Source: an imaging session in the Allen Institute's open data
# Faint gratings keep cortical interneurons active; strong, fast ones turn them down

Inhibition is often pictured as a brake that presses harder as the stimulus grows. In the primary visual cortex of this mouse, that picture held for about a third of a second. A high-contrast grating recruited the inhibitory neurons quickly, but their average response then collapsed, while a grating of only 5% contrast kept them active for as long as it lasted. Seven in ten cells, or half by the strictest count, sustained more activity for faint gratings than for strong ones. When a strong grating also moved fast, the population sank below its starting level.

Two minorities broke from the crowd. One cell in nine climbed slowly during the fast motion that suppressed its neighbours, and climbed sooner if it had just seen the same orientation. Another 3% were turned down by almost any grating, and most of these rose steeply with running speed.

## The circuit and the experiment

Cortical inhibitory neurons fall into a few families. Parvalbumin (PV) cells inhibit the cell bodies of excitatory neurons, somatostatin (SST) cells inhibit their dendrites, and VIP cells mainly inhibit other interneurons. Lamp5 and Sncg cells make up most of the rest. Much of their drive comes from the local excitatory cells they restrain, so their activity reflects the state of the whole network.

Here the calcium indicator jGCaMP8s was targeted to all these families at once. Two-photon imaging followed 794 cell bodies at eight depths from 41 to 380 µm, roughly layer 1 to layer 4, at 9.5 frames per second. The cells carry no family labels, so every identity suggested below is a guess.

The mouse, an eight-month-old male, had no task. Two months of water restriction had ended five days earlier, so the session probably followed behavioural training, but nothing in it measures learning. Gratings drifted in eight directions for 2 s each, with 1 s of grey between them. Two blocks varied contrast from 5% to 80% at a drift rate of 1 Hz. Two others varied drift rate from 1 to 15 Hz at 80% contrast. There were 1,093 gratings, 27 blank trials and six minutes of grey in the middle. The mouse ran faster than 10 cm/s for 72% of the hour.

Responses are fractional changes in fluorescence (% ΔF/F) from just before the grating; a large background signal makes them underestimates, especially in the shallow planes. "Sustained" means the grating's last second. Uncertainties are standard errors, across trials for responses and across cells for proportions, and counts of significant cells allow 5% false discoveries.

## 1. The preference for contrast reverses within half a second

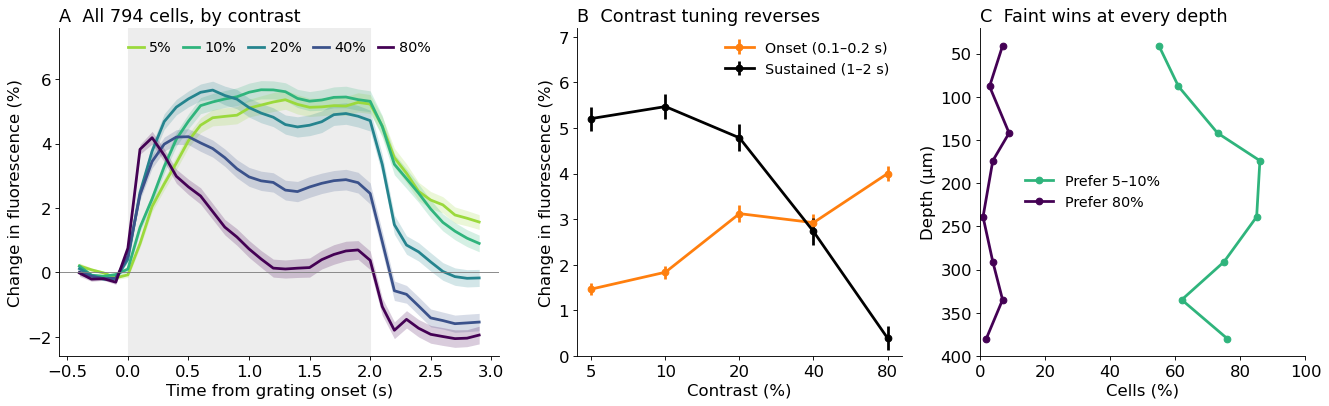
At onset the interneurons behaved like a conventional brake. Between 0.1 and 0.2 s, their mean response grew from 1.5% ΔF/F at the lowest contrast to 4.0% at the highest. The strong response peaked at 0.2 s and fell away. The faint response took about 0.3 s to reach half height, overtook the strong one at about 0.4 s, and stayed up. Sustained responses to contrasts of 5, 10, 20, 40 and 80% were 5.2, 5.5, 4.8, 2.7 and 0.4% ΔF/F, each ±0.3. Blank trials in these blocks gave 0.5 ± 0.6%.

In all, 71% of cells sustained significantly more activity at 5–10% contrast than at 80%, and only 5% did the opposite. Shuffled trials yielded almost none. Cells preferring faint gratings far outnumbered those preferring strong ones at every depth, making up 55% in layer 1 and about 85% at 174–239 µm. The flat average at high contrast does hide a split: 19% of cells stayed above their blank-trial response and 14% fell below it.

The average preference appeared in both contrast blocks, for all eight directions, and whether the mouse ran or stood still. The surrounding mesh of inhibitory axons and dendrites, the neuropil, shared it and may inflate the count. With that signal subtracted in full, a severe correction, 50% of cells still preferred faint gratings and 8% strong ones.

Earlier work with similar gratings found that VIP cells and many layer 2/3 excitatory cells favour low contrast, whereas SST cells and most deeper excitatory cells favour high contrast (Millman et al., 2020, eLife). VIP cells are a minority of interneurons, so the preference seen here probably extends well beyond them. One explanation is that a large, strong grating first excites the circuit and then suppresses its recurrent excitation, and the interneurons lose their drive along with their excitatory partners. Mouse cortex is known to work as an inhibition-stabilized network, in which excitatory and inhibitory firing can fall together (Sanzeni et al., 2020, eLife). Excitatory cells were not recorded here, so this remains a hypothesis.

## 2. Fast motion suppresses interneurons, most of all near 290 µm

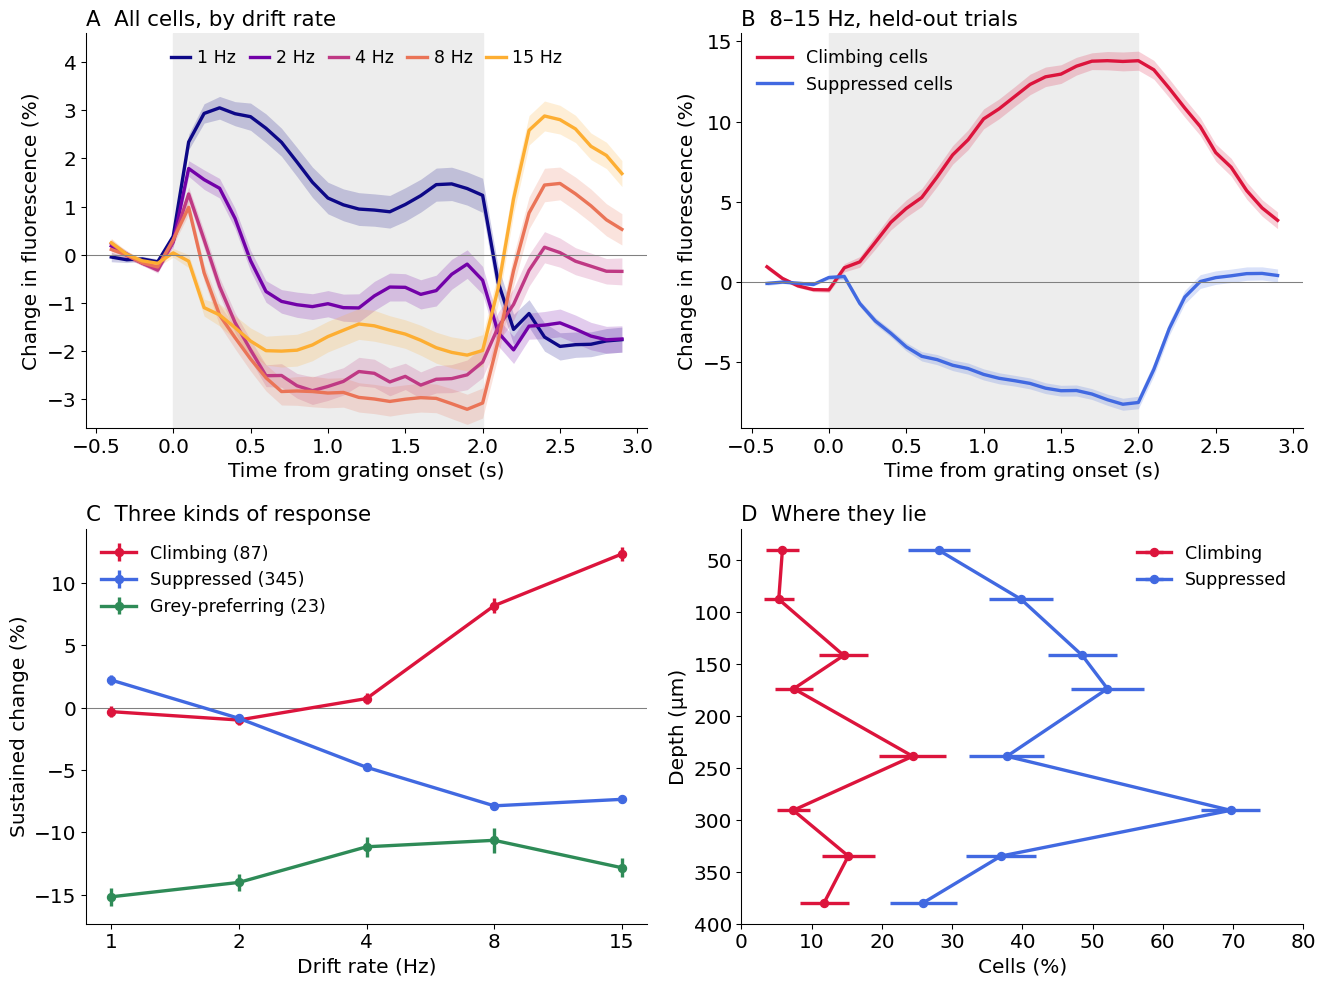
Speeding up a strong grating pushed the population below baseline. The mean sustained response was +1.2% ΔF/F at 1 Hz, −0.7% at 2 Hz, −2.5% at 4 Hz, −3.0% at 8 Hz and −1.7% at 15 Hz. The onset burst shrank too, and at 15 Hz it was gone.

At 8–15 Hz, 345 cells (43%) fell significantly below both their baseline and their 1 Hz response. These suppressed cells lost 7–8% ΔF/F and were halfway down by 0.47 s. They were otherwise good visual responders: faint, slow gratings raised them by about 6.5%. Of the cells identified in one block, 92–98% also fell in the other, half an hour apart. The drop was the same size during running and standing, which argues against brain movement as its source.

One depth stood out. At 291 µm, 70% of cells were suppressed, against 38% and 37% in the planes about 50 µm above and below. Moving from 1 Hz to fast drift lowered the response of the median cell there by 11% ΔF/F, compared with at most about 3% elsewhere, although unequal backgrounds exaggerate that gap. The peak appeared in both blocks, among bright cells alone, and after full neuropil subtraction, when 63% of that plane's cells still qualified.

This depth is probably near the top of layer 4, where thalamic input arrives. One guess is that these are largely PV cells, following local excitatory cells that prefer slow motion, though PV cells are usually excited by gratings (Bugeon et al., 2022, Nature). A mere loss of visual drive would leave them at baseline. Falling below it requires that fast motion either inhibit them or remove excitation they receive even from a grey screen. With one field of view per depth, the sharpness of this band needs confirming in other mice.

## 3. One cell in nine climbs slowly during fast motion

Eighty-seven cells (11%) did the opposite. These climbing cells gave almost no sustained response to strong gratings at 1–4 Hz, then gave 8.2% ΔF/F at 8 Hz and 12.3% at 15 Hz. Of those identified in one block, 91–96% also rose in the other, and all 87 survived full neuropil subtraction. They made up 24% of cells at 239 µm and only 5–6% in the two shallowest planes. A suppressed cell typically lay about 35 µm away, so local dimming by blood flow cannot easily explain the two opposite signs.

Their average response reached half height only after 0.80 s (95% interval 0.75–0.86 s) and levelled off near the end of the grating. A few individual cells were quick, but most were slow. The indicator does not set this pace, because the same group reached half height in 0.31 s for faint gratings.

Slow recruitment suggests SST cells, whose excitatory inputs strengthen during repeated firing (Pala and Petersen, 2015, Neuron). Against this, only 8% of climbing cells preferred high contrast at 1 Hz, as SST cells are reported to do, while 57% preferred low contrast.

It is tempting to suppose that the climbing cells silence the others, but the evidence points away from that. The suppression led the climb by about 0.3 s. At 4 Hz it was already well developed (−4.8% ΔF/F) while the climbing cells barely responded (+0.7%). Across repeats of the same fast grating, the two groups did not reliably trade off: their correlation ranged from about −0.1 to +0.4, depending on how running and neuropil were allowed for. Climbing cells may add to the suppression later, but something faster probably starts it.

## 4. Slow gratings leave a trough, and fast ones end in a rebound

What happened after a strong grating depended on how fast it had moved. Between 0.3 and 0.7 s after a 1 Hz grating ended, the population lay 1.7% ΔF/F below its earlier baseline. After a 15 Hz grating it jumped to 2.6% above, peaking at 0.4 s. Both blocks showed this, as did trials when the mouse stood still. In 43% of cells, but only 14% without neuropil, activity at that moment exceeded both the baseline and the level during the grating.

The six minutes of grey put these swings in perspective. Comparing running with running, activity in the short gaps between gratings was on average 2.7% ΔF/F lower than during prolonged grey. The rebound after 15 Hz merely brought the average back to the prolonged-grey level, while the trough after 1 Hz lay 4.6% beneath it. Only gratings of 20% contrast or less held the population clearly above that level. The ordinary baseline in this experiment is therefore already a depressed state. Recovery took seconds: activity crept up by 3.0% across a blank trial, as much as the whole overshoot after 15 Hz.

Most of the jump was the release of the suppressed cells, which regained about 8.5% ΔF/F yet ended only 0.8% above their baseline. The overshoot came from elsewhere: about a third from climbing cells whose signal was still fading, and most of the rest from cells in neither group, which reached about 3%. A plausible account is that slow, strong gratings fatigue the excitatory pathway for seconds, while fast ones hold it down without tiring it, so that it recovers as soon as they stop.

## 5. Repeating an orientation weakens the onset but strengthens what follows

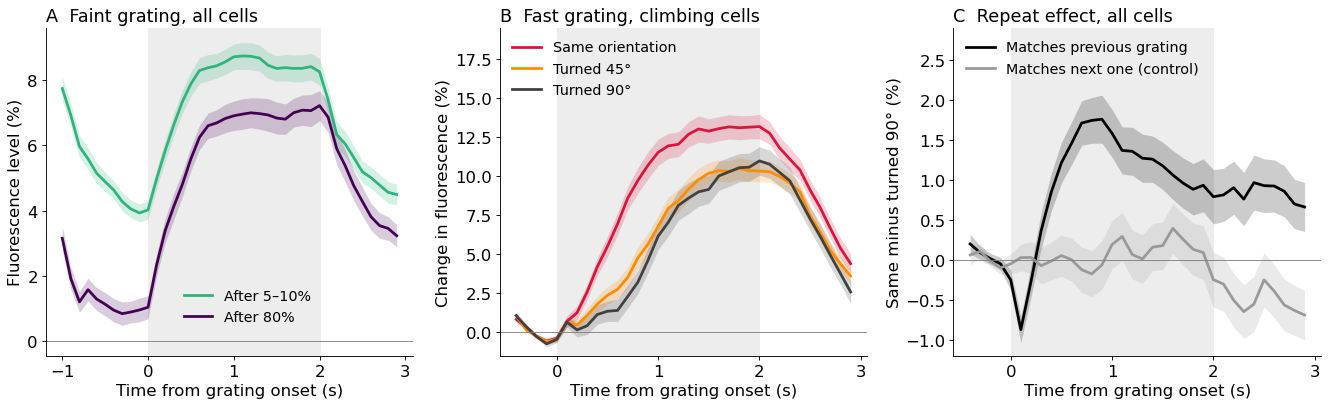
The trough carried into the next trial. A faint grating raised the population to a level of 8.5% ΔF/F when it followed another faint one, but to only 6.7% when it followed an 80% grating. The cells started lower and rose at least as far, so the earlier grating had mainly lowered their starting point.

Orientation left a more surprising trace. In the drift-rate blocks, a grating with the same orientation as its predecessor evoked a smaller onset than one turned by 90°, by 0.6 ± 0.2% ΔF/F. That is ordinary adaptation. Within about 0.3 s, however, the sign flipped. Between 0.5 and 1.5 s the repeated orientation evoked 1.4 ± 0.25% more activity, roughly enough to cancel the average suppression in these blocks. The enhancement was significant in 125 cells, and just one cell showed the reverse. Without neuropil about half as many qualified.

Climbing cells showed it most strongly. In that window their response to fast gratings nearly doubled, from 5.5% to 10.5% ΔF/F, and their time to half height shortened from 0.94 to 0.58 s.

This memory was narrowly tuned. It largely vanished with a 45° turn, yet survived a reversal of drift direction, so it concerned the orientation of the stripes. It was equally large in both drift-rate blocks. In the contrast blocks it appeared for gratings of 40–80% contrast but not for fainter ones. Running speed did not differ on repeats, and a match with the upcoming grating, which cannot have an effect, changed no cell significantly.

One reading is that the suppression itself adapts. If a strong grating engages an orientation-selective suppressive pathway, a repeat would find that pathway weakened and let more activity through. That would explain why the enhancement is late and needs high contrast, and climbing cells might be slow because they must wait for early suppression to wear off. Yet the suppressed cells gained only about 1% on repeats, no more than cells in neither group. Lingering facilitation of excitatory synapses, strongest onto climbing cells, is an alternative that these data cannot exclude.

## 6. A few cells fall for almost any grating and rise with running speed

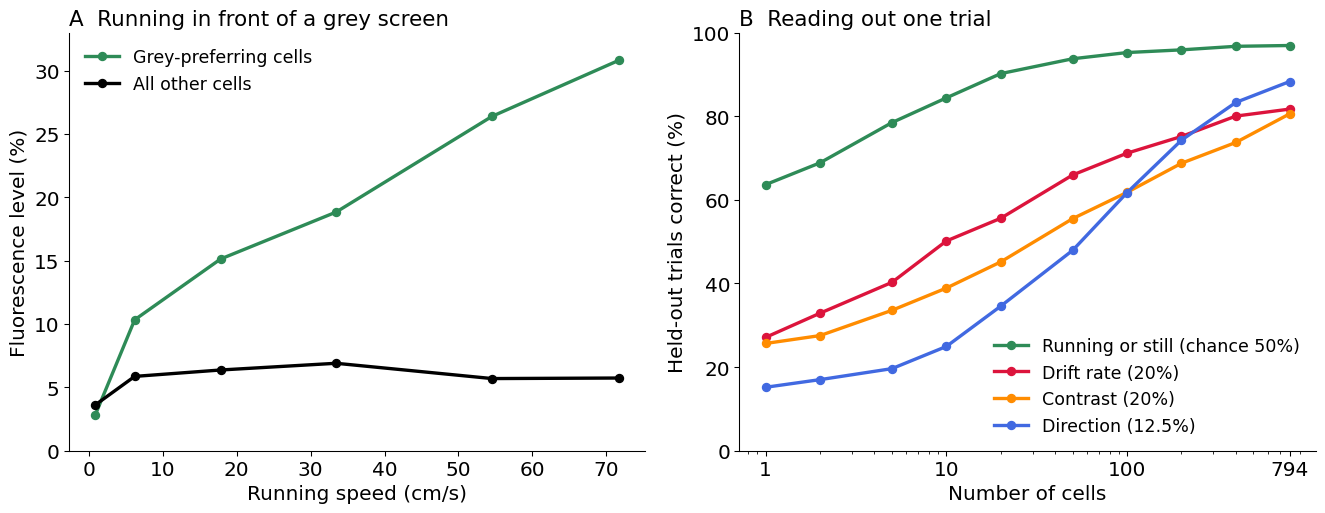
Running raised activity widely. During gratings, 81% of cells were more active at higher running speeds and 9% less active (63% and 12% without neuropil). Running doubled the sustained response to faint gratings, from 3.1% to 6.1% ΔF/F. In front of prolonged grey, the average distinguished little more than moving from standing, but it hid opposite signs: 28% of cells rose with speed and 17% fell.

Twenty-three cells (3%) were significantly suppressed even by faint gratings, a count that grew to 57 without neuropil. Of the 23, all but two fell at every contrast and drift rate. Even 5% contrast lowered them by 6% ΔF/F, and 80% contrast lowered them by 16%. None lay in the two shallowest planes, and 15 lay at 239–291 µm.

Although singled out by their visual responses alone, most of these grey-preferring cells followed running speed closely. During prolonged grey their activity rose steadily from 3% ΔF/F at rest to 31% at about 70 cm/s. Their median correlation with speed was 0.57, against 0.03 for all other cells, and removing neuropil left this unchanged. They were not the only speedometers: 19 of them had a correlation above 0.4, but so did 62 other cells, most of which were excited by faint gratings. Nor did gratings erase their speed signal. Its median correlation was still 0.50 during faint gratings and 0.24 during strong ones.

They probably combine a movement or arousal input with visual suppression sensitive enough to be engaged by the faintest grating. They are thus most active when the animal runs fast before an empty screen. Sncg cells that respond to gratings are almost exclusively inhibited (Bugeon et al., 2022, Nature), which makes them a candidate. VIP cells are another, although those are typically excited by faint front-to-back motion, and this group fell for all eight directions.

## 7. Twenty cells reveal running, but direction takes hundreds

A linear readout, trained on one half of the session and tested on the other, told running from standing on 90% of trials using 20 randomly chosen cells. Twenty cells also told faint from strong gratings 90% of the time. These are signals that most of the population shares, and the neuropil alone reported running almost perfectly.

Direction was spread more thinly. Among eight directions, where chance is 12.5%, accuracy was 35% with 20 random cells, 62% with 100 and 88% with all 794. The cell bodies carried this information themselves: accuracy stayed at 86% without neuropil, whereas neuropil alone gave 62%. The full population identified the five contrasts on 81% of trials and the five drift rates on 82%. Shuffled labels gave chance performance.

Direction remained readable at 5% contrast, though less well than at 80%: a readout trained on all contrasts scored about 77% and 92%. The response to faint gratings therefore carries real visual detail and is more than general arousal. It was also biased: 47% of cells (about 30% without neuropil) responded best to one direction, which only about 20% favoured in strong, slow gratings. That direction is front-to-back in the convention of Millman and colleagues, who found the same low-contrast bias in VIP and layer 2/3 excitatory cells. Interneurons may inherit such modest preferences from the excitatory cells they pool, so that many weakly tuned cells add up to an accurate signal.

## What this session suggests

In this mouse, sustained inhibitory activity was greatest for faint, slow patterns; faint, fast ones were never shown. Strong patterns produced a brief burst followed by suppression, which deepened with drift rate up to 8 Hz and eased when an orientation repeated. Much of this fits one hypothesis: a sensitive excitatory drive is opposed by a delayed, orientation-selective suppression that needs high contrast and itself adapts.

The source of that suppression was not found. The few cells that preferred high contrast could supply it, as could deeper layers or a withdrawal of thalamic input. Calcium in cell bodies is also an indirect measure of firing, and less interneuron activity need not mean less inhibition relative to excitation. Pupil size and eye movements were unavailable, so arousal is accounted for only as far as running reflects it. Molecular identification of the climbing cells, the grey-preferring cells and the suppressed band near 290 µm would show whether these three patterns belong to three cell types.

